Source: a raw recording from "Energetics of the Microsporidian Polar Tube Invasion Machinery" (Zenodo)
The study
The authors film live spores of the microsporidian Anncaliia algerae in a germination assay, in which a spore may fire its polar tube, the invasion apparatus. They vary the medium with methylcellulose, a thickener that raises viscosity, at 0, 0.5, 1, 2, 3 and 4%.

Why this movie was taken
It is one of many single-spore recordings collected across these concentrations; this is spore 8 at 0.5%. It is a single panel of greyscale high-speed transmitted light (exact contrast method uncertain) with no fluorescent marker; brightness reflects refraction and focus. The field is 72.6 by 38.3 µm at 0.1524 µm per pixel; 116 frames, 7.59 ms apart (about 132 per second), cover 0 to 0.87 s. Time 0 is only the clip start; the germination trigger, its timing and the temperature are unknown. The authors cropped the clip in space and time around one spore, which is not marked; other spores and their tubes may be in view. All frames are kept, with light smoothing and a fixed nonlinear contrast curve that boosts faint detail. No clock or scale bar is evident in the frames shown.

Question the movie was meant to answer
What do the spore and any polar tube do over time in medium of this viscosity, for comparison with other methylcellulose concentrations?

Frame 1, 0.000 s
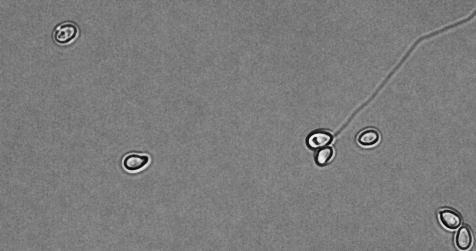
Each oval body here is an *Anncaliia algerae* spore, about 4 µm long: a parasite packed inside a rigid, chitin-containing wall. From other work, a dormant spore holds a polar tube coiled around its cargo (the sporoplasm with its nuclei), anchored at the anterior end, with a vacuole at the posterior. On germination, pressure, probably osmotic, is thought to rupture the thin apical wall. The tube then shoots out, turning inside out as it goes, and the cargo is squeezed through it toward a host cell. The whole sequence takes a second or so. Methylcellulose raises the drag on the tube, so the experiment asks how the firing machinery copes with that load; 0.5% is a low dose in the series.

At clip start the spores are in different states. One member of the touching central pair appears to have fired already: a thin, kinked tube runs from beside it for nearly 30 µm before leaving the field, although the crowding leaves its exact source uncertain. The teardrop-shaped spore on the far side of the field has a dark, drawn-out tip, which could be an apex beginning to open or simply its shape or tilt. The remaining spores show no tube and look ungerminated, but empty ones cannot be excluded from one frame.

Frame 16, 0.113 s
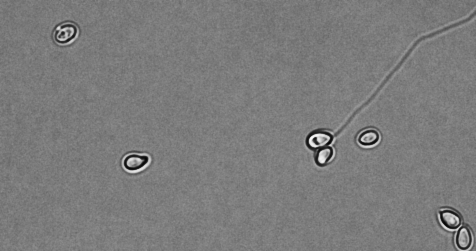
No spore fires in this first 0.11 s, and the tube already outside keeps the same path, kink and thickness. Firing spores of this species are known to extend tubes at roughly 100 µm/s or more, so this is long enough for a new tube to grow by a good 10 µm, and none has appeared.

The still shaft does not prove that its spore has finished. A tube that lengthens by turning inside out at its tip leaves the wall behind it in place, and this tip lies outside the field. No bulge of cargo travels along the visible stretch, so the sporoplasm has either passed already, not yet arrived, or is too faint to resolve without a label.

The teardrop spore's drawn-out tip is equally unchanged. That weakens the idea of an apex bursting open and favours a fixed shape or tilt, though a slow build-up before rupture could still look like this.

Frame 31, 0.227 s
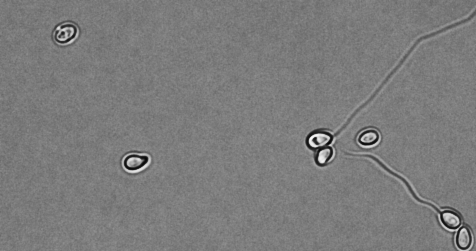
The upper spore of the touching pair near the field's edge germinates. Its pointed free end, which must be the anterior, shows a tiny protrusion by about 0.15 s. This creeps out by less than 1 µm in the first 15 ms; then about 17 µm of polar tube fires by 0.227 s, for a total of roughly 18 µm. The tip averages nearly 300 µm/s with no sign of slowing, close to the maximum reported for this species (up to 300 µm/s, PMC10468886), so 0.5% methylcellulose has not stalled it over this stretch.

The bends nearest the spore stay almost where they formed while new tube appears beyond them. This fits eversion: tube material travels up inside and turns out at the tip, so the laid wall need not slide through the viscous medium. The tip veers as it passes the neighbouring spore, perhaps deflected by contact or flow.

The fired spore keeps its outline, as expected of a rigid wall, but its contents rearrange abruptly from about 0.17 s. The bright body in its posterior half breaks up and shifts, while the touching neighbour's interior does not change. The coiled tube is probably unwinding and the vacuole and cargo moving, though none can be identified without a label. No cargo is recognisable in the tube yet. The earlier tube and the teardrop spore do not change.

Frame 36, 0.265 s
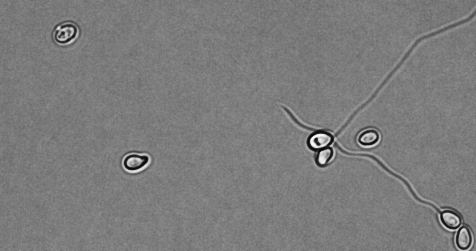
The tube fired at about 0.15 s keeps everting and reaches the touching central pair. Its tip arrives beside the upper spore by 0.235 s, becomes hard to separate from the spore's edge at 0.242 s, then emerges on the far side at 0.250 s and curves away. As the tip reaches it, the upper central spore jumps about 0.17 µm within one frame and stays there, while the nearby single spore does not move. The tube therefore pushes this spore, so the two must lie at nearly the same depth. A second firing from the central spore is possible because their edges overlap, but the push, continuous timing and path favour one tube skirting it.

On that reading, the tube adds about 13 µm in 38 ms, roughly 330 µm/s along its path, for a total of about 30 µm. The last steps may be slightly slower, but this is within measurement error. Neither the spore nor 0.5% methylcellulose has stalled the driving force.

The older bends stay in place, and the newest stretch keeps its curve while the tip moves on, again as eversion predicts. No cargo bulge is resolvable, and no other spore clearly fires.

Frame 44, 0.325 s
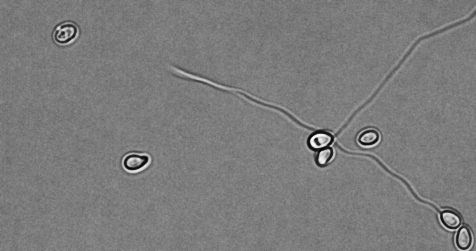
The spore keeps driving eversion beyond the central pair. Its tube adds about 18 to 19 µm in 60 ms, roughly 300 µm/s, for a total near 48 µm. That is close to the earlier speed and shows no progressive slowing within this interval, so 0.5% methylcellulose has still not stalled the machinery at this length.

The tip swings as it advances, heading level at 0.272 s, veering at 0.287 s and levelling again at 0.295 s. The curve just past the central pair straightens by up to about 1 µm, correcting my note that the newest stretch kept its shape. Fresh tube wall is therefore flexible, probably bending under tip forces and viscous drag, while the older bends toward the spore stay put, still favouring growth at the tip.

The distal stretch reverses contrast, probably because it tilts out of focus, so its true length may be greater. The reversal does not identify cargo. No other spore visibly fires.

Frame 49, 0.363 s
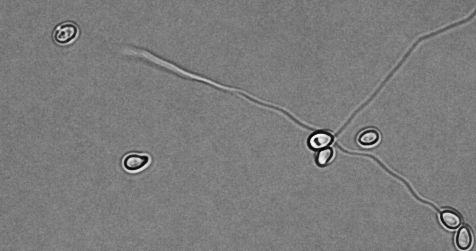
The germinated spore is still everting its tube, but the visible tip now advances more slowly: it adds about 7 to 8 µm in 38 ms, roughly 200 µm/s compared with about 300 µm/s before. The visible length reaches about 56 µm. The driving force may be fading, or drag and internal resistance may be rising as the tube lengthens. However, the distal tube also broadens and fades out of focus, so it is probably climbing or diving, which would shorten its apparent advance. Slowing is therefore possible but not established, and 0.5% methylcellulose has clearly not stalled eversion.

The tip heads straight until about 0.356 s, then turns to run nearly level by 0.363 s, leaving a fresh bend behind it. Wall laid down at the earlier tip position stays almost in place, again favouring growth at the tip. The broadening follows the focus change and is no evidence of sporoplasm passing. The other spores and the earlier tube do not visibly change.

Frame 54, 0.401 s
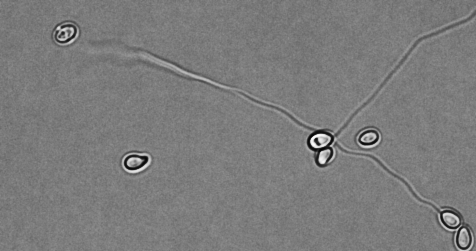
The spore is still everting its tube, but the visible tip advances more slowly again: about 5 µm in 38 ms, roughly 140 µm/s against 200 before, for a visible length near 61 µm. The first step, to 0.371 s, covers nearly 2 µm, and later steps are mostly about 1 µm or less. A second slower interval fits fading driving force or rising resistance as the tube lengthens. Yet the newest stretch is so defocused that its end is uncertain, and a tube leaving the focal plane would look the same. The frames cannot separate these, but the tube has not stopped.

The bend formed at about 0.36 s stays almost in place while new tube appears beyond it, again as tip eversion predicts. The soft distal stretch becomes slightly wavy by 0.401 s, perhaps flexing. It approaches the far spore in projection, but that spore is sharp and unmoved, so the tube is probably at another depth. No cargo is resolvable.

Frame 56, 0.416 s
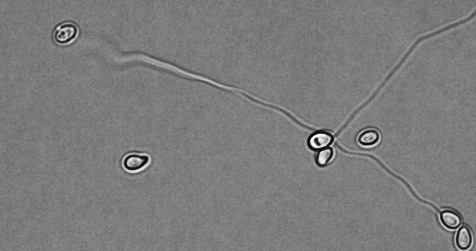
The newest stretch of the fired tube now buckles sideways instead of simply lengthening. The slight wave seen at 0.401 s deepens at 0.409 s and becomes a distinct kink by 0.416 s. Wall just beyond the previous bend swings by nearly 1 µm in 15 ms, and the part beyond the kink now angles more steeply toward the far spore. The faint end hardly advances in projection, though it is too blurred to measure.

A flexible tube would buckle this way if the spore's pressure kept adding material while the tip met resistance, perhaps from viscous drag or contact with a surface. The tube could also be tilting or swinging in depth, since wall near the kink becomes better defined. Either way, fresh distal wall does not stay exactly where it is laid, whereas the older tube nearer the spore holds its path.

The far spore shows no push, so contact with it remains unproven, and no cargo is resolvable.

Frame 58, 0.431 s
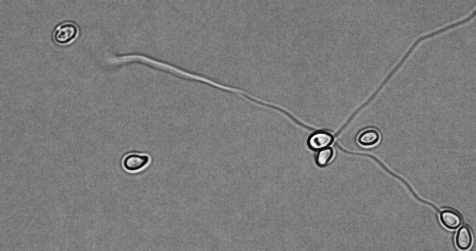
The fired tube's distal end is probably swinging out of the focal plane, so its advance can no longer be measured. The hazy stretch beyond the kink, which pointed toward the far spore at 0.416 s, thins at 0.424 s and is almost gone by 0.431 s. It fades largely in place while the proximal tube keeps its path, so steep tilting in depth explains the loss better than retraction into the spore, although a real pull-back of the unseen tip cannot be excluded.

Meanwhile, the better-defined wall extends about 1 µm farther from the earlier bend, and the kink shifts outward with it instead of deepening. The flexible wall is probably being reoriented, and part of it brought nearer focus, rather than newly everted. This weakens my buckling explanation and makes motion in depth at least as likely.

Whether eversion continues is unknown. No cargo is resolvable, and no other spore fires.

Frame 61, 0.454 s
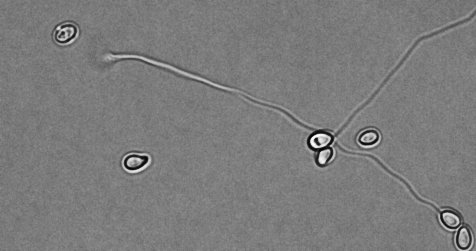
The fired tube's flexible distal end keeps reorienting, with little visible lengthening. The stretch beyond the last bend, which sagged at 0.431 s, swings sideways by roughly 0.5 µm and runs nearly level by 0.454 s, while the bend itself and all the older tube stay put. The tube wall also sharpens into a cleaner line and the remaining haze gathers into a small bright spot at its visible end. The distal tube is therefore probably settling into a more uniform depth, then turning steeply at the spot.

The visible end moves outward by only about 0.8 µm in 23 ms, roughly 35 µm/s and far slower than during the firing; unbending of the sag may account for part of it. Eversion may have nearly finished, or the tip may still be advancing along the viewing axis. The spot could instead be the tip itself or the first cargo emerging, but it does not swell into a clear droplet, so I would not call it sporoplasm. The spore's outline is unchanged, and no other spore fires.

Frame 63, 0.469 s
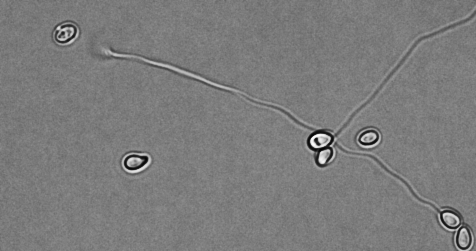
The fired tube's distal end is still bending rather than clearly lengthening, so my note that it was settling was premature. The last few micrometres pivot about the bend in the same direction as before, carrying the visible end about 0.8 to 0.9 µm sideways in 15 ms. The end also gains roughly 0.4 to 0.7 µm of reach from its spore. The bend shallows as this stretch lines up with the older tube, which stays in place, so straightening could supply that gain without new tube.

An unseen tip still everting and pushing against the medium or a surface could lever the soft wall this way, as could elastic unbending after a buckle or drift in the fluid. The bright spot becomes a streaked, hazy end that swings with the tube and does not round up into a droplet. That favours tube tilting steeply out of focus over emerging sporoplasm, though it does not exclude the tip itself. The far spore stays put, and no other spore fires.

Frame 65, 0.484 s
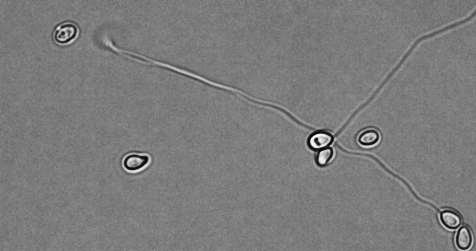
The fired tube's distal end keeps swinging and is now probably pivoting in depth as well as sideways. Its visible end moves about 1.3 µm in the same direction as before, in two roughly equal steps, and gains at most 0.3 µm of reach from its spore. The former bend nearly straightens and a new, sharper one forms just behind the end, while the older tube stays put. Continued eversion of an unseen tip could be levering the soft wall, but elastic unbending or fluid motion would also fit.

Over roughly 5 µm behind the end, the tube resolves into two lines that rejoin at both ends. A similar split occurs farther back where the tube's contrast reverses, so this stretch is probably crossing the focal plane. Passing cargo widening the tube, or a doubled strand, is possible but less supported.

A hazy dark arc around the end becomes broader. It could be steeply tilted, defocused tube or the first sporoplasm emerging; without a distinct droplet, emergence remains unproven.

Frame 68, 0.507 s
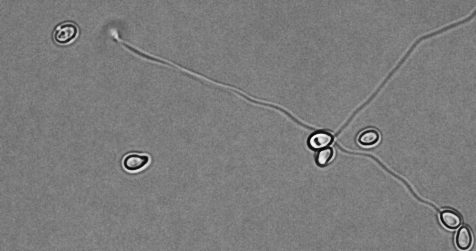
The fired tube's soft distal stretch keeps bending, and its visible end stops gaining reach from its spore. The end moves about 1.6 µm sideways in the same direction as before, while its distance from the spore falls by only about 0.3 µm, near measurement error. The last 10 µm or so bows into a smooth curve, but the older tube stays put. Swinging and steeper tilting are enough to account for this. Real shortening is less likely at this stage: in this species the tube is reported to shorten rapidly once sporoplasm is released (PMC10468886), and no release is visible.

The dark-cored, two-edged stretch spreads about 4 µm back toward the spore, replacing the bright tube. Cargo heading for the tip should move the other way, so this supports the distal tube shifting through focus and weakens the passing-cargo idea.

The bright end becomes more compact while the hazy arc around it fades. It does not swell, so neither continued eversion nor sporoplasm emergence is demonstrated, and no other spore fires.

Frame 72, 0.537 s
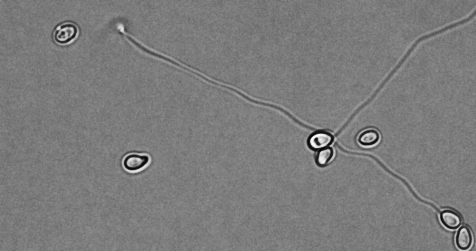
The fired tube's distal end keeps swinging the same way, but more slowly, and it shows no measurable extension. The visible end moves about 1.3 µm sideways in 30 ms and loses roughly 0.5 µm of reach from its spore. The last few micrometres curl more strongly while older tube nearer the spore stays put. Because the motion is mostly across the tube's own direction, bending and tilt can account for much of the lost reach, so real shortening is not required, though it remains possible. Elastic relaxation damped by the viscous medium would fit the slowing swing, as would a weakening push from an unseen tip.

The two-edged, dark-cored stretch spreads another several micrometres back toward the spore, approaching the earlier contrast-reversal site. Much of the distal tube is therefore probably changing depth together, not just its end. Cargo moving outward would not produce this backward spread. The bright end and its faint dark arc move together without rounding into a droplet, so sporoplasm release is still unproven. No other spore fires.

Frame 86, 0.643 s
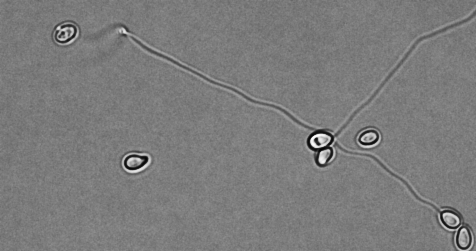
The fired tube enters a long pause. Its distal end stops the sideways swing by about 0.55 s, then drifts back roughly 0.6 µm, and its reach from the spore changes by less than 0.5 µm, so the in-focus tube is neither extending nor clearly shortening. In earlier work, firing has such a static phase, when most sporoplasm transport is thought to occur before cargo emerges at the tip (PMC10381864). Cargo is therefore probably moving through the tube now, although none is seen. The interior of the fired spore, rearranged during firing, also changes little.

Beyond the bright end, faint bands are detectable from about 0.56 s and by 0.643 s fan out over roughly 6 to 8 µm toward the far spore. They probably mark the two edges of one defocused tube leaving the focal plane, wider as depth increases. That strengthens the view that the bright spot is a steep bend rather than the tip. Because the bands reach farther with time, the hidden stretch may still be everting slowly, or may be tilting back toward focus; diffuse material leaving the tip is less likely but not excluded.

The two-edged look gives way to a more uniform dark core that now reaches the older tube, fitting a common depth rather than passing cargo. No droplet of sporoplasm is recognisable, and no other spore fires.

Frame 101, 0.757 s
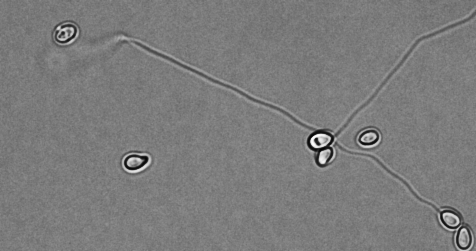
The visible tube stays nearly still until about 0.749 s, although the defocused bands beyond the bend strengthen and lengthen slightly until about 0.70 s. Then the tube moves abruptly: within one 8 ms frame its bright bend shifts sideways by nearly 1 µm and opens, and the wavy stretch between the bend and the central pair straightens. At the same time, a faint rounded patch about 3 µm across appears beside the far spore, roughly 11 µm beyond the bend and in line with the defocused bands.

This is the best candidate so far for sporoplasm emerging from the hidden tip. The pause before it would fit cargo transit, and pressure or cargo reaching the tip could briefly stiffen and straighten the tube. The tube would then reach about 67 µm in projection, and the bend was not its end. However, no cargo is seen travelling, and the patch is out of focus and present in only one frame, so a tip or loop of tube swinging toward focus could look similar. No other spore fires.

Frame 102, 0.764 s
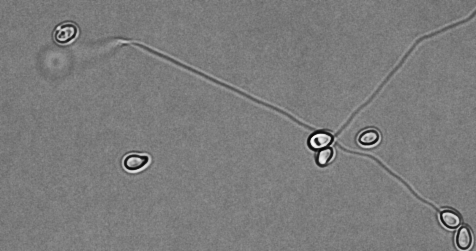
The fired spore is now probably delivering its sporoplasm through the hidden tip of the tube. The faint patch beside the far spore persists and, within one 7.6 ms frame, becomes a round body with a dim centre, a paler disc about 3.5 µm across and a darker halo. It moves by only about 0.5 µm. Such concentric rings suggest a compact, roughly round object out of focus, like a droplet, and weaken my alternative of a swinging loop of tube. Defocus prevents a true size measurement, and a tip viewed end-on or a drifting particle is not excluded.

At the same moment, the tube pulls straighter: its bend shifts another 0.7 µm or so sideways, and small waves smooth out both beyond the central pair and, slightly, nearer its spore. Pressure or cargo passing inside could tighten the tube this way, though no cargo is seen travelling. If this is release, it comes about 0.6 s after firing, so 0.5% methylcellulose did not prevent delivery. No other spore fires.

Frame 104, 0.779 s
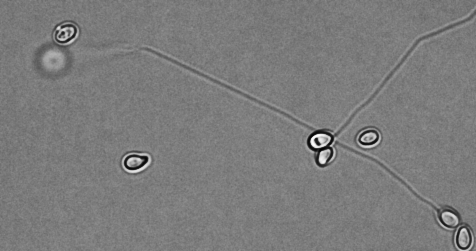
The fired spore's sporoplasm is probably still emerging and gathering into a droplet at the hidden tip. The round body beside the far spore becomes much more contrasted over 15 ms, with a brighter disc and a stronger dark rim, and shifts by only about 0.5 µm. Its pale disc stays near 3.5 µm wide, so the change may mean more material, a move toward focus, or both.

At the same time the fired tube grows fainter, near its spore as well as far from it, while the older tube keeps its contrast. A local focus shift would not readily affect both ends alike, so the tube is probably beginning to empty and narrow as cargo leaves. In another microsporidian, empty tubes are narrower than cargo-filled ones (PMC10931468).

The tube also pulls tight along its whole length. Bends near its spore that had stayed put since firing now flatten, and the distal bend draws back by roughly 1.5 to 3 µm, mostly in the last 8 ms. Beyond it, a faint double-edged stretch points toward the droplet and becomes longer as the bend retreats, so much of the retreat may be a change in where the tube tilts. Real shortening is probably smaller. Tension is still likely: the fired spore starts to move toward its tube, and its rim blurs, as motion or tilt during the exposure would cause. No other spore fires.

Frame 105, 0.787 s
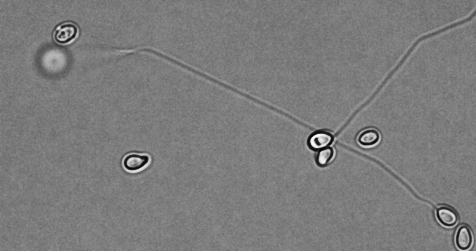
The fired spore is probably still delivering its cargo, but the fast pull-back of its tube has nearly stopped. The presumed sporoplasm droplet stays within about 0.1 µm of its place and keeps its width, yet its contrast rises by about a quarter in this one frame and its dim centre starts to fill. The tube continues to fade, as an emptying tube should. Material is therefore probably still arriving, although a move toward focus could add contrast too, and defocus still hides any attachment to the tip.

The distal bend withdraws by only about 0.5 µm in this frame, much less than over the previous two. The double-edged stretch beyond becomes sharper and brighter, so it is probably moving toward focus.

The fired spore itself jumps about 0.5 µm toward its tube, far more than over the previous 15 ms, and parts from its touching neighbour. The tube just outside it folds into a small kink. Tension alone should keep that segment straight. The spore is therefore advancing faster than the nearby tube retreats, perhaps through recoil after tension drops, or is turning slightly at its anchorage. This tempers my reading of tension along the whole tube. No other spore fires.

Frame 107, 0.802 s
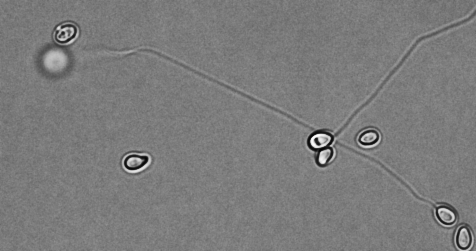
Delivery is probably nearing its end as the fired tube slackens after its rapid pull-back. The presumed sporoplasm droplet keeps its width and shifts only about 0.2 µm toward the tube, near measurement error. It gains about a fifth more contrast, less than in the steps before, and its dim centre nearly disappears. The tube fades further along its length while the older tube does not, which fits the last cargo leaving; a continuing change of focus at the droplet could contribute.

The tube's distal bend stops withdrawing and eases about 0.5 µm or more back toward the droplet, while the stretch beyond it loses its forked, two-edged look and resolves into a single, gently wavy line. More of this hidden tube is therefore coming toward focus, and it leads toward the droplet, which strengthens the link between them. The last few micrometres remain too faint to show whether they are still attached.

The fired spore creeps another 0.2 µm or so toward its tube, mostly in the first 8 ms, and the small kink outside it persists. Waves at the far end and a kink near the spore both fit a tube no longer pulled taut, perhaps recoiling elastically under viscous damping. No other spore fires.

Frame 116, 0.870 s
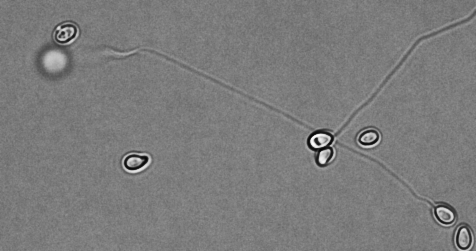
The fired spore's germination now looks mechanically complete: its tube is relaxing, and the presumed sporoplasm stays as a stable droplet beside the far spore. Over 68 ms the droplet moves by only about 0.1 µm and neither widens nor spreads, and its contrast levels off by about 0.82 s. That is expected if bulk delivery is over and a membrane holds the cargo together.

The fired tube fades to roughly half the contrast it had before the droplet appeared, both near its spore and beyond the central pair, while the older tube stays the same. It has probably emptied and narrowed along its whole length.

The tube's distal wave deepens by about 0.825 s, then changes little, while its bend stays put. That fits slack left after the pull-back. The outermost stretch forks and fades again, so my note that more hidden tube was coming steadily into focus does not hold, and attachment to the droplet remains unproven. The fired spore creeps roughly another 0.3 µm toward its tube, and the kink outside it persists.

At 0.5% methylcellulose, this spore therefore everted at least about 60 µm of tube, mostly within 0.25 s of firing, and probably delivered its cargo about 0.6 s after firing. The earlier tube stayed in place and no other spore fired.

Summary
A microsporidian spore stores its infectious sporoplasm inside a rigid wall, with a coiled polar tube that everts under pressure and carries the cargo out. One *Anncaliia algerae* spore does this here. Its apex opens by about 0.15 s, and after a slow first micrometre tube is added at about 300 µm/s until 0.325 s. The spore's contents rearrange as it fires, and the tube pushes the upper central spore aside by about 0.17 µm as it arrives (0.242 s). Older bends stay put while new tube appears beyond them, as tip eversion predicts. Visible advance then slows, reaching about 56 µm at 0.363 s and 61 µm at 0.401 s. From about 0.41 to 0.55 s the soft distal tube bends, swings and tilts out of focus, so its tip is lost; it then stays almost still until 0.749 s.

A faint patch appears beside the far spore at 0.757 s and becomes round by 0.764 s, probably emerging sporoplasm. Its contrast rises until about 0.82 s while the tube fades to about half its contrast, so delivery probably takes about 60 ms. The tube straightens, its distal bend retreats by a few micrometres by 0.787 s, and then it slackens. The droplet persists to 0.870 s. A tube fired before the clip keeps its path, and no other spore fires.

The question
The movie answers it partly, but firing is clear. In 0.5% methylcellulose, one spore everted about 60 µm of visible tube within 0.25 s (0.152–0.401 s), at up to about 330 µm/s. If the droplet is at the tip, the tube reached about 67 µm in projection. Delivery is probable, starting about 0.6 s after firing (0.757–0.82 s), and the droplet lasts to 0.870 s.

Final length, the cause of slowing and the moment eversion stopped are unresolved, because the distal tube left focus. Attachment to the droplet was never seen. One firing shows this viscosity permits germination; it cannot show a viscosity effect without the other concentrations. Timing also varies at this dose: in two sister recordings at 0.5% (spores 3 and 9), the droplet appears more than 1 s after firing.

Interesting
1. About 0.35 s separates the last measurable advance from the droplet. Earlier work describes such a static phase, when most cargo is thought to travel (PMC10381864), and here most of the change inside the spore is over by about 0.45 s, before the droplet. Both favour cargo moving through, or waiting in, a tube already laid. Defocused bands beyond the bend lengthened until about 0.70 s, however, so the hidden tip may also have kept growing. Fast volumetric imaging with labelled nuclei and tube would test this.

2. As the droplet appears, the fired spore starts to move, mostly in one jump between 0.779 and 0.787 s, and ends about 1.2 µm away from its touching neighbour. Tube tension probably pulls it, with recoil or turning as alternatives; the tube of this species is known to shorten rapidly once sporoplasm is released (PMC10468886), and spore 9 is also drawn toward its tube as its droplet grows. I am confident of the movement, moderately so of tension. The bend's retreat overstates any shortening, because the stretch from bend to droplet lengthens as the bend withdraws. Three-dimensional tracking of tube and spore, or holding the spore in an optical trap, would test it.

3. The fired tube fades by nearly half along its length during delivery, near its spore as well as beyond the central pair, while the older tube is unchanged. Spores 3 and 9 show the same fading as their droplets form, and spore 6, which releases no visible droplet, keeps its tube contrast. The tube probably empties and narrows; in *Vairimorpha necatrix*, empty tubes are narrower than filled ones (PMC10931468). I am fairly confident of emptying. Contrast is not specific to cargo, because each stretch also dimmed by about a third within 0.2 s of being laid. Labelled wall and cytoplasm, or electron microscopy of tubes frozen before and after release, would test it.

